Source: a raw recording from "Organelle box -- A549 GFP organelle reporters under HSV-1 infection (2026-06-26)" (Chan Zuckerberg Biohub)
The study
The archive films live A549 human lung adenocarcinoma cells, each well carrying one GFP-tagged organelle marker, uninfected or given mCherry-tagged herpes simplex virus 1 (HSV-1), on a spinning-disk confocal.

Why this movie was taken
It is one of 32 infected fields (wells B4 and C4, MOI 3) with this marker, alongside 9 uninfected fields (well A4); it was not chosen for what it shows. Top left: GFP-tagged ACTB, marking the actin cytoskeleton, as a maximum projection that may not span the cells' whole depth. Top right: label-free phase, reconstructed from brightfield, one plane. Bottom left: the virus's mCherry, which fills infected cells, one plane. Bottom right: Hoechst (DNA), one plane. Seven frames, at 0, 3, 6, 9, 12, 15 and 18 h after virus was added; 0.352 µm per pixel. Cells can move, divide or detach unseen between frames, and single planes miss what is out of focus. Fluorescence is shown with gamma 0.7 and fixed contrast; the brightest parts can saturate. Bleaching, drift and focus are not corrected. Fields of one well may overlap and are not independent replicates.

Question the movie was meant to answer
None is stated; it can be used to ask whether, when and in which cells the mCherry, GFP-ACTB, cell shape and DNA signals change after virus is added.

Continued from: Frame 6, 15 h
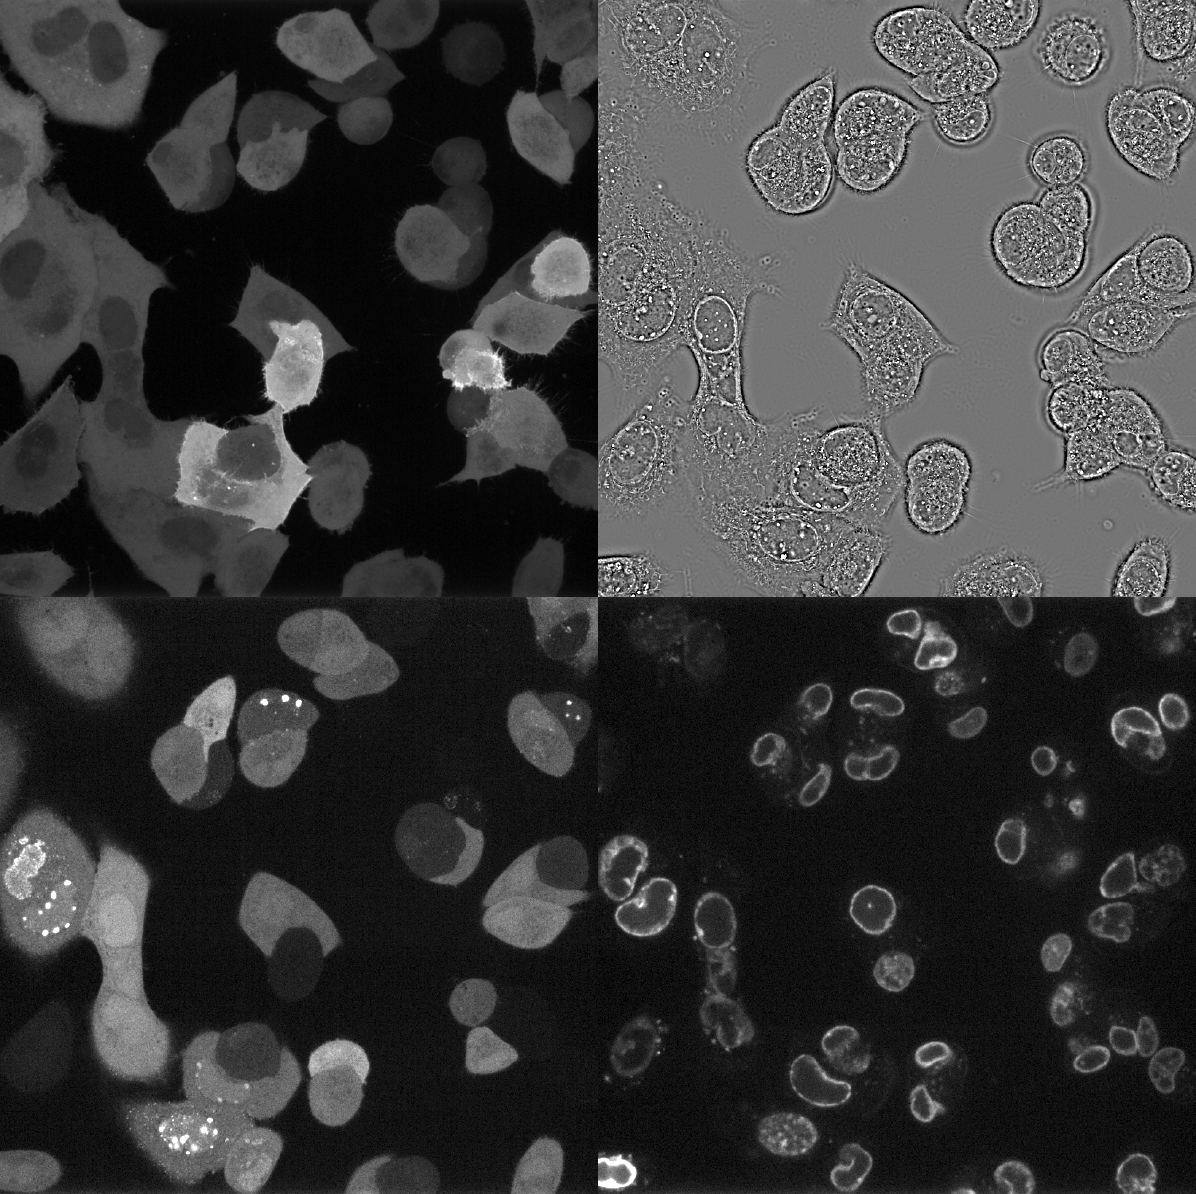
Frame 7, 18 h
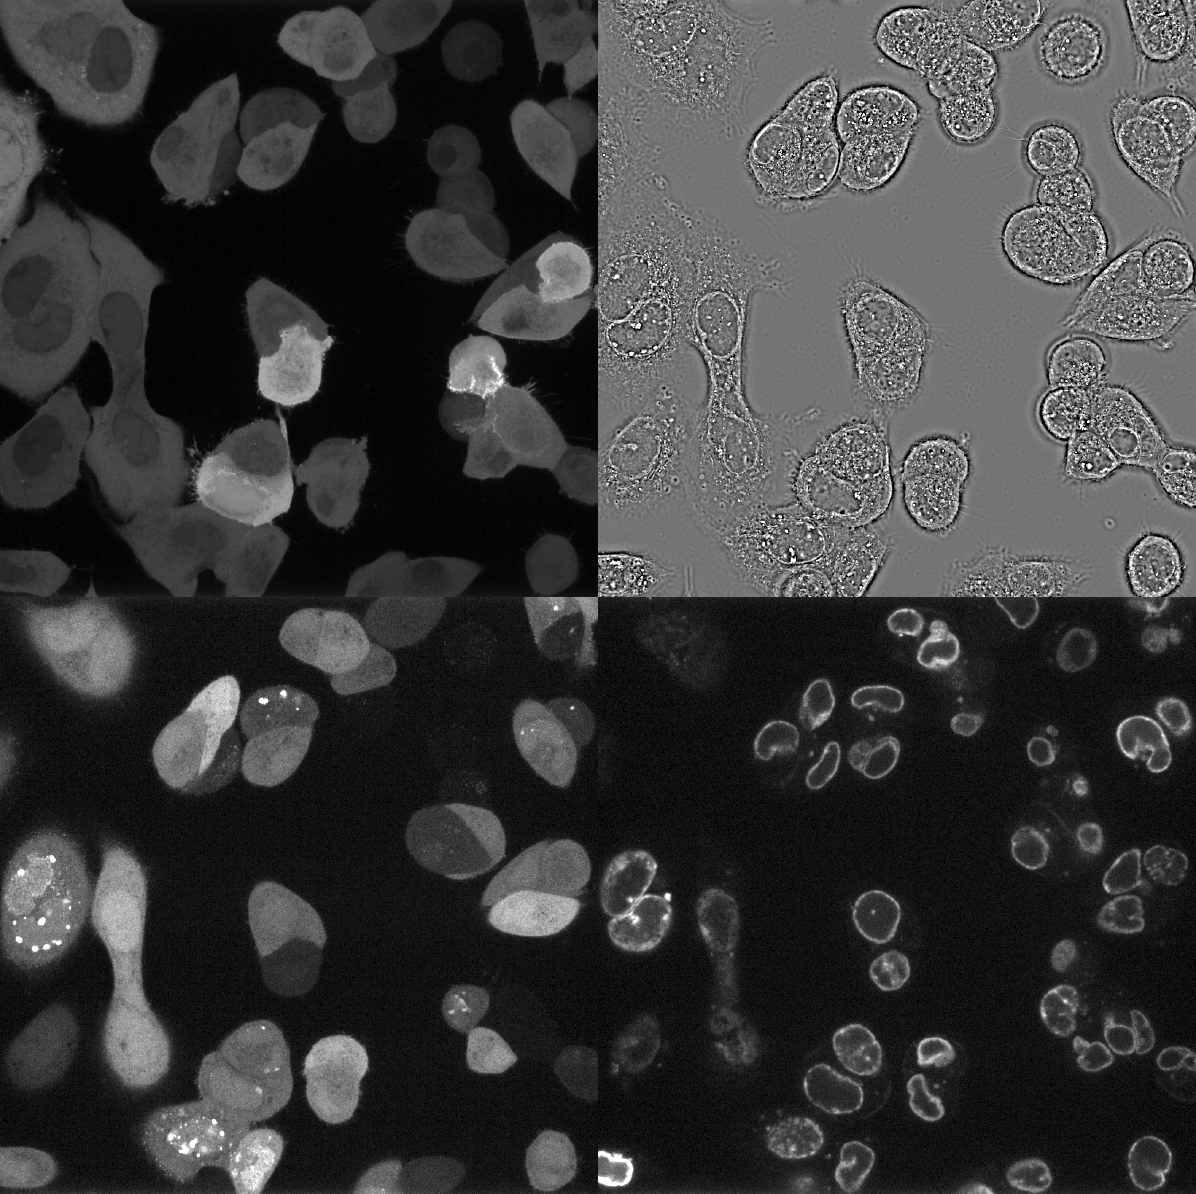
Viral expression is reaching cells that lagged behind. The mCherry-poor ball held by the infected high GFP-ACTB cell now matches its host's mCherry, has spots near one edge and a rimmed nucleus. It was therefore probably a live, late-expressing cell rather than one being digested, although transfer from its host cannot be excluded; their GFP-ACTB levels stay very different, which argues against fusion. The host has contracted, leaving spiky retraction fibres, and its crescent nucleus has become oval, so the nuclear deformation was reversible.

A second GFP-ACTB-rich ball, at the right, rises from weak to strong mCherry. The spiky cell with the mottled nucleus is now clearly positive, though only at about a quarter of its neighbour's level. The ball with the spiked actin edge still lacks detectable mCherry, so actin remodelling there does not require detectable reporter.

In the left-hand cell, spots have spread around the periphery, suggesting continued assembly or redistribution of viral product. A thin mCherry-poor line still crosses the neck of the waisted body, and phase shows oblique lines there too, while both ends stay strongly positive. A cell boundary or cytoplasm between nuclear lobes could produce it, so whether the body is one cell or two remains unresolved. Most cells stay intact at 18 h; widespread lysis is not visible.

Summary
HSV-1 expresses its genes and replicates in the nucleus while A549 cells keep remodelling actin, which sets their adhesion and shape. At 0 h the cells form a nearly closed layer without mCherry. By 3 h many have retracted, leaving actin-containing fibres and, in some, blebs, with reporter barely detectable in one cell. At 6 h viral expression is clear in a few cells, and some nuclei carry chromatin at the rim around a dim interior, consistent with growing replication compartments. Two cells probably enter mitosis by 3 to 6 h: one yields two small balls with DNA fragments by 9 h, the other a waisted body whose division stays uncertain. At 9 h more than a dozen cells express mCherry and rounding is extensive. From 9 to 18 h mCherry strengthens, reaches late cells and, in some, gathers into larger spots, while chromatin rims become common. Rounded cells pack into groups, and some respread or extend processes. Infection is therefore asynchronous, and infected cells remain mechanically active. Most are still intact at 18 h, although cells that detached between frames would be missed.

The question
The movie answers this partly. mCherry is near background at 3 h, clear in a few cells at 6 h, widespread by 9 h and in most cells by 18 h. Shape changes first, at 3 h. DNA rims are clear from 6 h, with one nuclear lobe affected at 3 h, and can appear with background reporter; scored rims rise from 0 of 32 whole nuclei at 3 h to 4 of 28 at 6 h and 14 of 21 at 18 h. Three uninfected fields show no mCherry, no scored rims and growing rather than shrinking cover (41–46% at 0 h, 82–93% at 18 h), while this field falls from 88% to 51%; two other infected fields also retract and rim. Retraction and rims thus go with virus addition, although the uninfected wells began sparser and their handling is not recorded. GFP-ACTB per covered area dims modestly, mainly late and more than in the uninfected fields; its clearest changes are in edges, fibres, blebs and local patches, and follow reporter poorly. Some mCherry-negative cells round up, while strongly positive ones, including the waisted body, stay spread at 15 and 18 h. Lack of mCherry does not prove lack of infection.

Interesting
1. A ball indents a GFP-ACTB-rich infected cell, whose nucleus is a crescent at 15 h and oval at 18 h. This could be entosis-like enclosure, where a crescent outer nucleus is typical (PMC10907354), or pressing from above. The deformation is clear; enclosure is uncertain. Membrane dye with frequent z-stacks would separate them.

2. mCherry forms spots in some cells, here and in two other infected fields, yet the strongly positive waisted body has none; one left-hand cell held a reticulated patch over one nucleus and spots over another at 15 h. These may be different assembly stages, or aggregates. The difference is clear; its cause is not. Staining for ICP8 and capsid protein, FRAP and a viral DNA polymerase inhibitor would test this.

3. Three GFP-ACTB-rich cells lag: one ball turns from weakly to strongly positive between 15 and 18 h, a spiky cell becomes weakly positive at 15 h and clearer at 18 h, and one ball stays at background. The first two were delayed; the third may be delayed or uninfected. Another GFP-ACTB-rich cell was faintly positive at 6 h, so actin level does not simply protect. Confidence is low with so few cells. Scoring ICP4 against GFP-ACTB level across fields and independent wells would test it.

